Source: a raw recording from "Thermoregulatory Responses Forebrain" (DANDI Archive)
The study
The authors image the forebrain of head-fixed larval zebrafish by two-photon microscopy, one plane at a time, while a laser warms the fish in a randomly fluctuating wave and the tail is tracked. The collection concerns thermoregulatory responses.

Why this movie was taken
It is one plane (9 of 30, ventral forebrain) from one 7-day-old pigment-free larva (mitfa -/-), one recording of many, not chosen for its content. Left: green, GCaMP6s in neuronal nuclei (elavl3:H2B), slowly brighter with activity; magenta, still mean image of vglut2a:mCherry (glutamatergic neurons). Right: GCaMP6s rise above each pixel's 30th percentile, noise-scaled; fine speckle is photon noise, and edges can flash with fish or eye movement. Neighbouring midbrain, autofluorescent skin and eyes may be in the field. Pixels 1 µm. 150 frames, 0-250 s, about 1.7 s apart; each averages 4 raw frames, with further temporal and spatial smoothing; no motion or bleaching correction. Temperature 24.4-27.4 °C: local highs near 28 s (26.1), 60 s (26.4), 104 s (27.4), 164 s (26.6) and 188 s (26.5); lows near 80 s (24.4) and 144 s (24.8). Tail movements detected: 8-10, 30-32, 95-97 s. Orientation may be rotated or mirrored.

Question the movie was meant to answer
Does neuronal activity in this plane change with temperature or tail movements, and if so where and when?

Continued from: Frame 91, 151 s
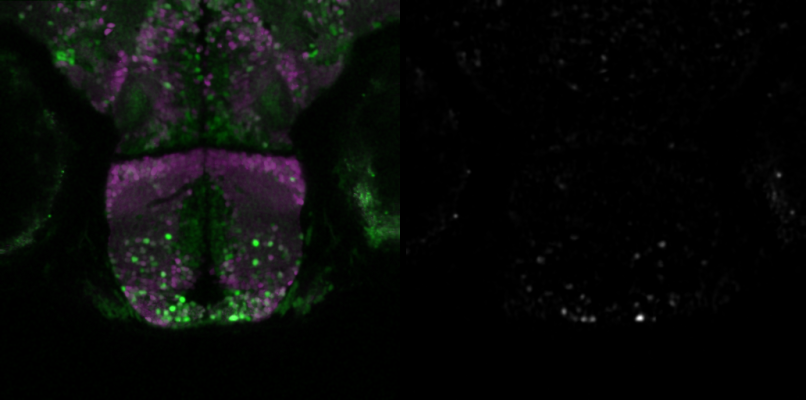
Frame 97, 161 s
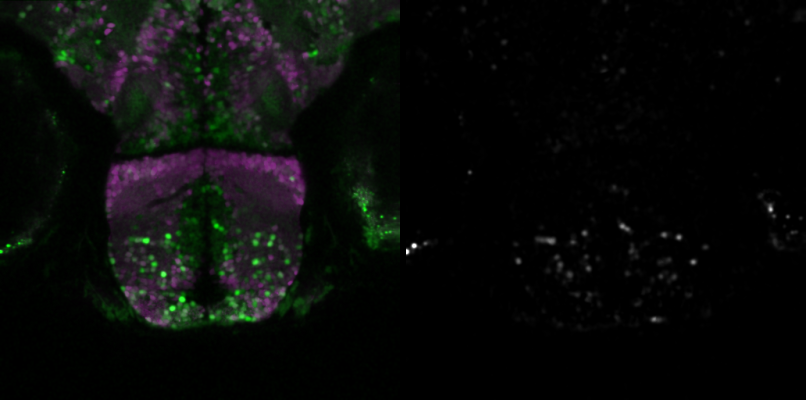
Telencephalic neurons brighten across both lobes as the fish warms from its 144 s low towards the 164 s high, reversing the collapse seen at 151 s. One nucleus beside the midline flares first at 153-154 s, then fades. Nuclei at the rear tip of the mCherry-poor midline zone appear by 154 s, and mid-lobe and lateral nuclei build up on both sides from 156 to 161 s, among them the lateral row that was brightest at the 104 s high. The front-margin cells fade. The elongated midline signal of the previous large warming returns at about 158-161 s and strengthens.

The return of the row and the midline signal, with no tail movement detected, makes these neurons better candidates for warming-driven input. It also divides the mixed rise seen at 97 s: the rear nucleus beside the midline that followed each tail movement stays dark now, so it does not simply respond to warming. However, one eye edge flares from 158 s, as it did then, so a repeated plane shift could expose some of the same nuclei; only the rises by 154-156 s clearly precede this flare, within the limits of smoothing.

The diencephalic midline signal weakens by 161 s despite warming, and the glutamatergic band stays mostly quiet.

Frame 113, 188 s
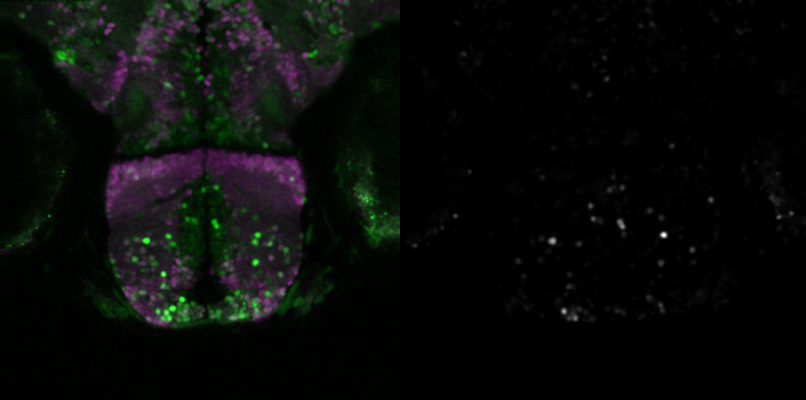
A small group of telencephalic neurons beside the midline follows temperature again, adding the 164 and 188 s highs to earlier bouts near 28, 48, 60 and 104 s. The elongated midline signal, which probably comes from adjacent nuclei, strengthens through the 164 s high and is most intense at 166-169 s. It weakens by 174 s, is essentially gone at 180-183 s soon after a 176 s low of 25.5 °C, and returns at 186-188 s. Nuclei across the midline and at the rear tip of the mCherry-poor zone take a similar course, and the inner lateral-row nucleus also peaks near both highs. Between them, at 178 s, the inner mid-lobe nucleus that brightened before the 80 s low is bright again. No tail movement is detected, so temperature-driven input, perhaps to subpallial inhibitory cells, is the better explanation.

Displacement remains an alternative. One eye edge is dim at 166-169 s, brighter at 180-183 s and dim at 188 s, but it was brightest near 97 s, when the midline signal was also bright, so the two are not simply opposed. A warm-phase lateral nucleus and its cool-phase neighbour also alternate at 174-180 s, either as cells with opposite responses or as a plane moving with temperature. The glutamatergic band stays mostly quiet, and diencephalic signal is weak.

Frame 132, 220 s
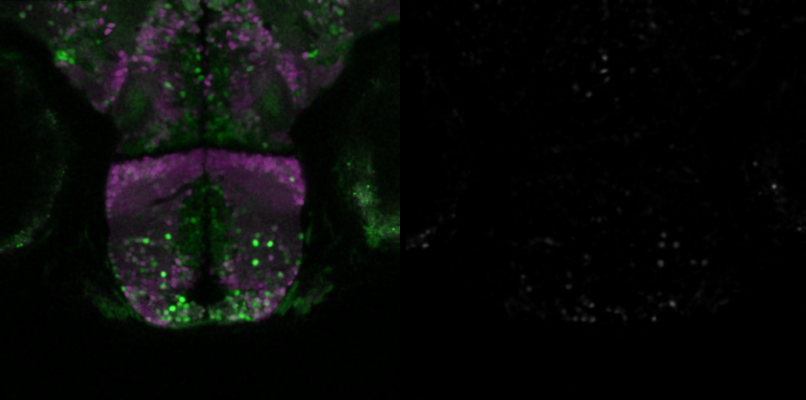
Telencephalic neurons lose calcium signal after the 188 s high as the fish cools from 26.5 to 25.4 °C at 200 s, with no tail movement detected. The elongated midline signal weakens by 193 s and is nearly gone by 196-198 s, as are its neighbours at the rear tip. This again fits warmth-driven input that subsides, and it precedes the abrupt loss at 205 s. It does not return at a small 208 s high of 25.8 °C, when only the inner nucleus of the lateral row brightens weakly. The inner mid-lobe nucleus active before the 80 s low brightens modestly at 203 and 216 s, near the 200 and 213 s lows, which supports a cool-active response.

Neurons near the front margin, probably olfactory bulb, brighten at 193-198 s, along with some probable midbrain nuclei. Both eye edges and the front outline brighten too, so displacement probably contributes. At 205 s most telencephalic signal vanishes as one eye edge flashes, yet several nuclei return by 210 s, which points to a transient plane shift rather than silencing. Only weak, scattered activity remains by 220 s.

A small diencephalic midline group stays visible from 198 to 220 s, through the 205 s shift and through both rises and falls of temperature. Its activity is probably genuine and more likely spontaneous than thermal. The glutamatergic band stays mostly quiet.

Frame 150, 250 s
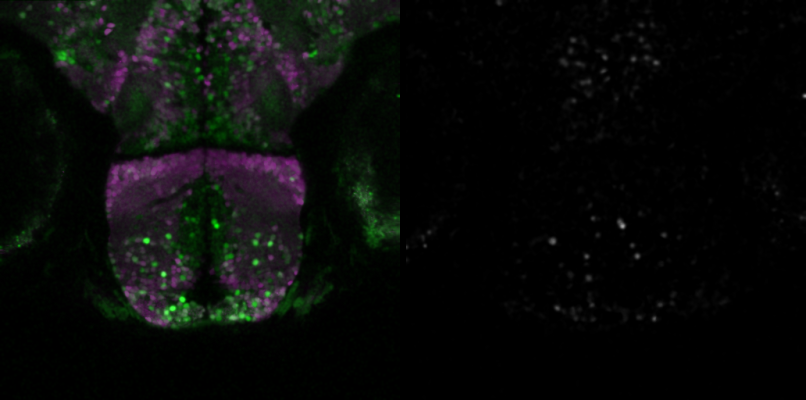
The diencephalon produces two synchronous bursts, its broadest activity since the early movements. Many nuclei on both sides of its midline rise together from 235 s, peak at 238 s, lose more than half of that rise by 243 s, and rise again to a second peak at 247-248 s. They are fading at 250 s. The onset precedes the main eye-edge change at 239-242 s, so a shared input firing twice is more likely than a depth shift, though a shift could alter which nuclei are seen. No tail movement is detected, and one burst falls near a 237 s low of 25.2 °C and the other near a 248 s high of 25.8 °C, so neither temperature nor movement explains both.

Telencephalic neurons continue to alternate with temperature. The elongated midline signal and a counterpart across the midline return weakly at 225 s, with the 224 s high of 26.0 °C, fade, and reappear at 248-250 s as the fish warms again. Around the 237 s low, the mid-lobe nucleus and its lateral and front-margin companions from the cooling at 76 s return instead, with a nucleus just lateral to the midline signal. A plane moving with temperature could also alternate them.

The glutamatergic band stays mostly quiet.

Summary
In other larval zebrafish work, heat detected by skin sensory neurons reaches the forebrain through relays and influences swimming, and the preoptic area contributes to temperature-guided navigation (PMC13121368). Here, nuclear GCaMP6s shows sparse activity in the front half of both telencephalic lobes, while the glutamatergic band, probably pallium, stays almost silent. Two telencephalic sets alternate with temperature. The warm-phase set, with an elongated signal beside the midline and a lateral row, recurs around the 28, 48, 60, 104, 164 and 188 s highs and weakly at 224 and 248 s. The cool-phase set, with a mid-lobe nucleus and front-margin cells, builds at 67-76 s and returns near the 176 and 237 s lows. Other neurons brighten after tail movements (8-10, 30-32, 95-97 s). Diencephalic nuclei on both sides fire together in two bursts, at 238 and 247-248 s. Slow calcium clearance blurs timing, and eye-linked plane shifts probably contribute to many abrupt changes, including the collapses at 151 and 205 s.

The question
Yes for temperature in a minority of telencephalic neurons; possibly for movement. Of 167 bright spots, 22 follow and 23 oppose temperature (correlation beyond 0.5 after removing eye-edge patterns), against at most seven in total when the temperature record is shifted in time. The best warm-phase nucleus, beside the midline at the rear of the active zone, correlates at 0.78 and peaks 2-5 s after most highs; it misses those at 124 and 208 s. Overall telencephalic activity does not follow temperature. Skin and eyes show no matching pattern, and the tissue moves sideways by less than 0.1 µm per degree, but depth was not measured, so a plane moving with temperature is unlikely rather than excluded. For movement, one rear nucleus beside the midline rises after all three movements and at no other time, and the first two movements raise a similar set; the third, during strong warming, does not. Brain displacement at each movement could mimic this, and three events are few. The glutamatergic band shows no clear response to either, and only a few diencephalic spots track temperature.

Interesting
1. The glutamatergic band stays quiet while mixed cells in front of it are active. Pallial neurons may fire sparsely or need other inputs, but weak GCaMP6s expression could also explain it. The quietness is fairly certain, its cause is not. Odours or a convulsant would show whether these nuclei can report activity.

2. Warm-phase and cool-phase neurons lie close together: one mid-lobe nucleus is active near the 81, 116, 176, 200, 213 and 237 s lows, and a near neighbour at the 104, 164 and 188 s highs. Opposed inputs or local inhibition could produce this. Confidence is moderate, since a plane moving slightly with temperature would also swap neighbours. Repeated identical ramps with volumetric motion correction would test it.

3. The two diencephalic bursts, about 9 s apart, involve many nuclei on both sides while telencephalic activity remains sparse, and no tail movement is detected. They could reflect a shared neuromodulatory or hypothalamic input. Confidence that they are neural is moderate, because they begin before the main eye-edge change; their cause is unknown. Long recordings at constant temperature, with a calcium-insensitive reference and cell-type markers, would test whether they are spontaneous.

